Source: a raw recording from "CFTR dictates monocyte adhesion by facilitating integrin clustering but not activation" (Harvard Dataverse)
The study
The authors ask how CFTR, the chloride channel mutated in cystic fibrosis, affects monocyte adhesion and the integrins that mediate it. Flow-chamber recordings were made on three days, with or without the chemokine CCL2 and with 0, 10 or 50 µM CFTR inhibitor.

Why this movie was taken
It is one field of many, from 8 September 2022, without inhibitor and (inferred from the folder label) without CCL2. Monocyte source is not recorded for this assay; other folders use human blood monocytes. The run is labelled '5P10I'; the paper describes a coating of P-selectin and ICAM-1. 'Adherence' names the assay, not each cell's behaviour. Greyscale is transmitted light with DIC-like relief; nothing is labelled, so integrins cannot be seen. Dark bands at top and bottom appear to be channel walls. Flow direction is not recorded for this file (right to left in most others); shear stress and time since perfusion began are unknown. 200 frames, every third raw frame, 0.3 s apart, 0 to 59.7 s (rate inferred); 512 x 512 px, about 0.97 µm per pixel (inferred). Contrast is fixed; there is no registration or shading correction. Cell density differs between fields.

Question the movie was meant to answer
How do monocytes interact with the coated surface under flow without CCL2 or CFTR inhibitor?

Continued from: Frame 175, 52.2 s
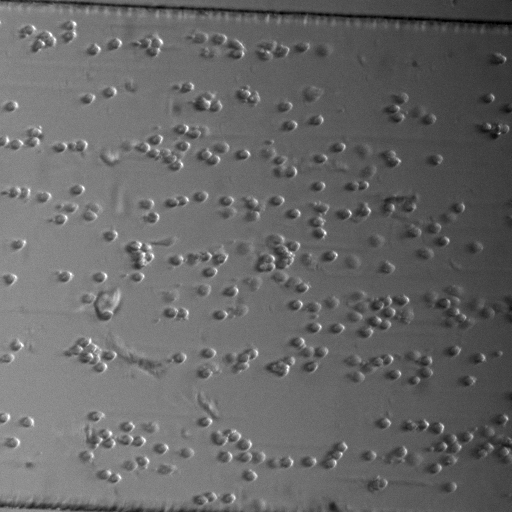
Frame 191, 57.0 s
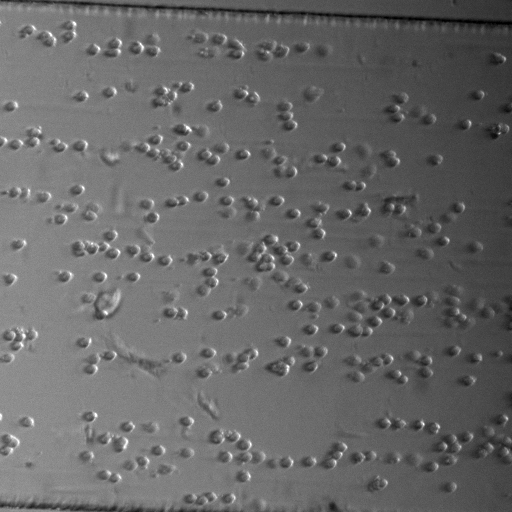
Clumps here keep ending as dispersed cells or as new groups around residents. The compact clump above the angular particle loosened after 52.2 s and unrolled along the flow. By 54.6 s its cells lay in a loose row, with only slow creep afterwards, as if drag broke cell-cell contacts while fresh P-selectin bonds braked individuals.

The clump that had packed against residents beyond the fuzzy strand drew together, then tore away after 54.6 s. By 55.2 s it was about 50 µm farther downstream among two stationary monocytes, and it stayed there to 57.0 s. The residents it had packed against all kept their places, so their bonds to the coating again outlasted their contacts with a clump.

Near the lower wall, the cells beside the small debris piece had left by 54.6 s, when a blurred group was already arriving at a resident roughly 80 µm downstream; by 54.9 s that resident had gained neighbours. This favours trapping by the debris over stable landing. Many singles still did not move, keeping the durable fraction distinct from this turnover.

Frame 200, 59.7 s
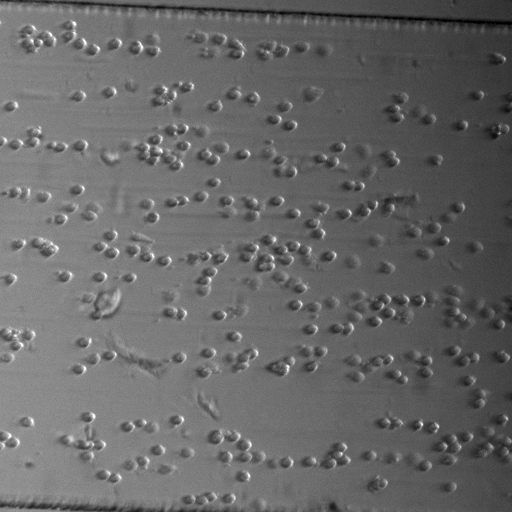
The monocytes end the recording as they began it, with a durable fraction holding while weaker attachments turn over. About 140 of the 195 cells tracked from the first frame, roughly 70%, are still within about 6 µm of where they started. Over the minute about a fifth of these holders lost more than 20% of their relief, while debris and many neighbouring cells kept theirs. Those cells have probably flattened, which fits an active, spreading response even without added chemokine.

The unrolled row above the angular particle split between 58.8 and 59.4 s. Its downstream cells slid about 40 µm as a small clump and stopped behind a resident, while the upstream cells held, so the front cells' fresh bonds were only temporary. Near the lower wall, another clump crept onto the small debris piece and spread around it by 59.7 s; trapping explains this without integrins. Near the upper wall, a clump still blurred at 59.4 s was sharp among a resident group at 59.7 s, too briefly to call arrest. One mid-channel single jumped nearly 50 µm by 58.8 s, then held.

Without added CCL2, most early cells hold here while newcomers often slip. Whether the holders use β2 integrins, dense selectin bonds or nonspecific attachment remains unresolved.

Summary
Monocytes here bind a coated surface that resists flow unevenly. In known recruitment, P-selectin–PSGL-1 bonds tether and roll cells, and β2 integrins then arrest them on ICAM-1. At 0.0 s nearly 200 cells were already captured. About 70% of them were within roughly 6 µm of the same place at 59.7 s, while the rest crept, slipped and re-caught, or detached. Some singles advanced at about 2-3 µm/s, fitting slow rolling. Over the minute about a fifth of the holders lost more than 20% of their relief, and a few became visibly broader, as if flattening on the coating. Clumps arrived repeatedly, braked among residents, then stretched, split and moved on (18-33 s, 42-59 s), and residents usually kept their places when the clumps left. From 34.5 to 36.9 s a large mass snagged on debris, slipped free and swept over several monocytes. They reappeared in its path and mostly held, though one slipped between 37.2 and 37.8 s. Debris also trapped clumps, which is not adhesion through receptors. Arrivals outpaced losses, and the visible cell population grew by about a quarter.

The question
The movie answers this partly. Without CFTR inhibitor, and apparently without CCL2, monocytes are captured and then hold, spread, creep, slip with recapture, or detach. Holding shows when 0.0 and 59.7 s are compared; slow movement at 0-7.5 s and 38.7-43.5 s; release and recapture at 26.4-28.8 s; resistance to disturbance at 35.4-38.7 s. Capture efficiency cannot be given, because incoming cell numbers are unknown. The holding cells may use β2 integrins, dense selectin bonds or nonspecific attachment; in human neutrophils, immobilised P-selectin alone supports firm adhesion and calcium signals without chemokine (PMC5291781). Spin was not resolved, so rolling is inferred from speed. Fields differ greatly: in a same-day 'Rolling' field without CCL2 or inhibitor, only about one tracked cell in eight stayed in place. One untreated field cannot show what CCL2 or CFTR does.

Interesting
1. Soft, low-relief cells are probably spread monocytes. Several round holders turn into this form without moving: one toward the upper wall becomes a broad disc by 21 s, and one in mid-channel loses half its relief by 59.7 s. Neighbouring cells and debris stay sharp, which argues against focus drift. I am fairly confident of the change and less sure of its cause. Interference reflection imaging with β2 integrin blockade would test whether it is integrin-driven spreading.

2. Residents seem to seed further capture: incoming cells overlap them and settle just downstream (24.6-25.2 s, 35.4-36.0 s). I am moderately confident, since obstruction could look similar. Blocking L-selectin or PSGL-1, with landing positions compared against random placement, would test it.

3. Many holders stay compact and round for a minute, and some survive the mass's passage, so resistance to detachment need not require visible spreading. I am fairly confident of the shape and uncertain of the bonds. Stepped shear with β2 integrin blockade, P-selectin blockade and uncoated controls would separate the possible mechanisms.

